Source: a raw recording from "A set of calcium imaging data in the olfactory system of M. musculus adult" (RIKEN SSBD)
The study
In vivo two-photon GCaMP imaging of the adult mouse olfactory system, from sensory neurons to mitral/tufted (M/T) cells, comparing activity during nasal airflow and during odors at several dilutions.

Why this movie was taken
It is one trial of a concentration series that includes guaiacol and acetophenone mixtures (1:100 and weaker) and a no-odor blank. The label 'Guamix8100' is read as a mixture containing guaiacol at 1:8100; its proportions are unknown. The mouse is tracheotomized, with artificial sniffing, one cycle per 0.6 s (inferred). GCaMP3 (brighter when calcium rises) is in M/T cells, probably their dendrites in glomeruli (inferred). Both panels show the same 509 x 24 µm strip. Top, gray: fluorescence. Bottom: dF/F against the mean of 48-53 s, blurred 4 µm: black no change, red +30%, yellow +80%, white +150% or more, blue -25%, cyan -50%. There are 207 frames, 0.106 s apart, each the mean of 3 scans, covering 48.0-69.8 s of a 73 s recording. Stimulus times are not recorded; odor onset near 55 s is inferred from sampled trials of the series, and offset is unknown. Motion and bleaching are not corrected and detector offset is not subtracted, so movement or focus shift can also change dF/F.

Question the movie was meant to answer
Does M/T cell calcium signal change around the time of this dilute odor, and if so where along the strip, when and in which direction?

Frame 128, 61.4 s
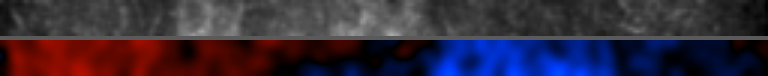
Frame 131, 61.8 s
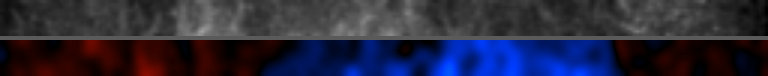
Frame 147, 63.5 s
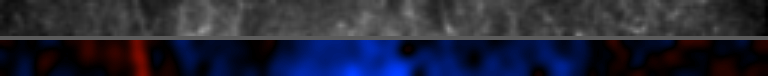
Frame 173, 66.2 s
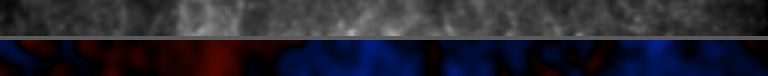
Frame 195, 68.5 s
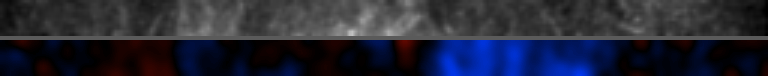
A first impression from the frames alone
The excited group with no airflow rhythm shows no post-odor low, whereas the two strongly excited rhythmic ones do. Seen: the far-end group fluctuated only about ±3% before odor, was excited to about +91%, pulsed with the sniff during odor, and then settled near baseline. The first responder and mid-strip territory beat with airflow before odor and afterwards lay at about -10 to -19% with little rhythm. The size of the excitation therefore does not predict the low. Inference: the low may be largely the loss of ongoing airflow-driven input, which the far-end group did not have, rather than a general after-hyperpolarization or exhausted indicator. It also separates airflow responsiveness from odor responsiveness across glomeruli.

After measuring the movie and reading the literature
Post-odor dips go with a missing sniff rhythm
In one mouse, parts of the olfactory bulb that normally pulse with each sniff dimmed after odor mostly while that pulsing was weak, and one strongly odor-excited part that hardly pulses dimmed little; what stops the pulsing was not tested.

First, what could not be tested: no movie stops the airflow, no flow or odor trace exists, and only one weakly rhythmic territory in one mouse is available. The regression that the first reader proposed, low against pre-odor rhythm, was weak (rho -0.26, n=20).

Most of this strip of mitral/tufted dendrites pulses with each artificial sniff, about 1.67 Hz, before odor. The far end pulses little: 2.7%, against 11.6% in the mid-strip and 15.3% in the first responder. It answered the odor strongly (+90% as displayed, +233% with the pedestal removed) and settled at +0.3 +/- 0.3%, while the mid-strip lay at -14%. The contrast is there, with corrections. 'No rhythm' means little rhythm. The first responder drops below baseline near 60 s, before the other territories stop responding, and recovers and sinks again later.

The other movies show the same strip, so each territory is its own control. In four odor trials, rhythmic territories were low (below -12%) in 28 of 31 windows with under 0.4 of their usual rhythm, 5 of 12 at intermediate rhythm, and 1 of 53 with nearly full rhythm; the blank gave 0 of 24. The mid-strip, after its largest odor peak, stayed near zero while it pulsed and fell to -16% when the pulse faded. The far end was low in 0 of 24 windows, though it reached -10.5% after acetophenone, unexplained and perhaps drift. A brightness loss of 20% would not remove over 60% of the pulse, so focus or bleaching is an unlikely main cause; a small z shift is not excluded. The right-hand territory kept pulsing, so airflow continued. A simple model gives a cost of roughly 17-35% for losing all sniff-driven signal in the mid-strip and first responder, and 3-11% in the far end (inference).

Level and rhythm come from one trace, so this is an association. What switches the rhythm off is open: sensory adaptation, inhibition and after-hyperpolarization all remain. The far end cannot exclude them, because a territory with little resting signal can hardly show suppression. Response size also counts: larger peaks go with deeper lowest windows (rho -0.68, n=16). And one territory rebounded to +42% in the 1:900 trial, which rhythm alone does not explain.

The source paper could not be read; its file label suggests that these traces are plotted. That suppression shows only against ongoing activity is published (PMC6597857), as is glomerulus-specific airflow drive (PMC13116878). What remains is a modest post-odor case of a known kind.

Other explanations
1. Adaptation, inhibition or M/T after-hyperpolarization as the switch that stops the rhythm. Not excluded and likely (0.6 that one of them is). First going below baseline during the odor points this way. Left cannot test it: with little resting sniff-locked signal, suppression would be nearly invisible (floor). The reader's opposition between lost input and after-hyperpolarization is therefore not supported by Left.
2. Response size contributes. Partly supported: rho -0.68 for the lowest window among rhythmic regions, n=16; against it, mean level versus peak rho -0.39 and Left's small lows despite peaks of 195-238%.
3. Indicator exhaustion or bleaching. Unlikely (0.05): Left does not show it, and levels recover within seconds.
4. Focus or motion. Unlikely as main cause (0.07): a pure brightness loss of 20% would cut rhythm about 20%, but quiet windows lose over 60%; lateral shift small; neighbours independent. z was not measured.
5. Residual odor excitation masking a Left low. Possible (0.12): Left decays with tau 0.36 s in the main movie and is then flat, but the blank evoked +53% there, so it is very sensitive to residual odor or the valve.
6. Airflow stopped. Unlikely (0.03): Right kept 1.00-1.10 of its rhythm in 4 of 4 odor trials.
7. Display scaling. It compresses Left most but does not create the contrast.

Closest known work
Nearest opened: PMC6597857, M/T imaging with artificial inhalation; it says suppression in GCaMP traces is apparent only when ongoing activity is high enough. Same: the floor principle. Differs: single cells, during odor, 0.25 Hz. Left as new: only the post-odor, territory-by-territory coupling of level and sniff rhythm, in one mouse.
PMC13116878 (opened): glomerulus-specific basal activity, partly airflow-evoked; cites airflow responses in about 50% of OSN-axon glomeruli and airflow-responsive mitral dendrites in about 80%. No post-odor analysis in the passages read.
PMC7378796 (opened): baseline sniff-locking of OSNs and M/T cells. No post-odor low in the passages read.
PMC11908152 (opened): excited and suppressed M/T glomeruli in awake mice during odor.
PMC7335155 (abstract opening only): antagonism in OSNs.
PMC3027679 (abstract opening only): nasal flow shapes bulbar odor response.

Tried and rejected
Rejected: duplicate or clipped frames, lateral motion, display compression as the source of the contrast, loss of airflow to the whole strip, drift (blank). Came out against or weak: pre-odor rhythm as predictor of mean low (rho -0.26, n=20; -0.16, n=16 rhythmic only; lowest window -0.52, n=20); odor peak is not irrelevant (-0.68 for the lowest window, n=16). Left alone shows no level-rhythm coupling (rho 0.03, n=30), as expected if its rhythm is near noise. A lingering bright line at px 138 was left out of Left as a separate local process.
Processing: the movie is an excerpt (48-69.8 s of 73), 3-scan averages, one thin strip, gamma and smoothing. Averaging lowers a 1.67-Hz rhythm only about 5% and equally everywhere, so it cannot make the contrast. The excerpt hides when the second low of First ends. Unsubtracted offset changes percentages by 1.7-2.6x, not their order in time.

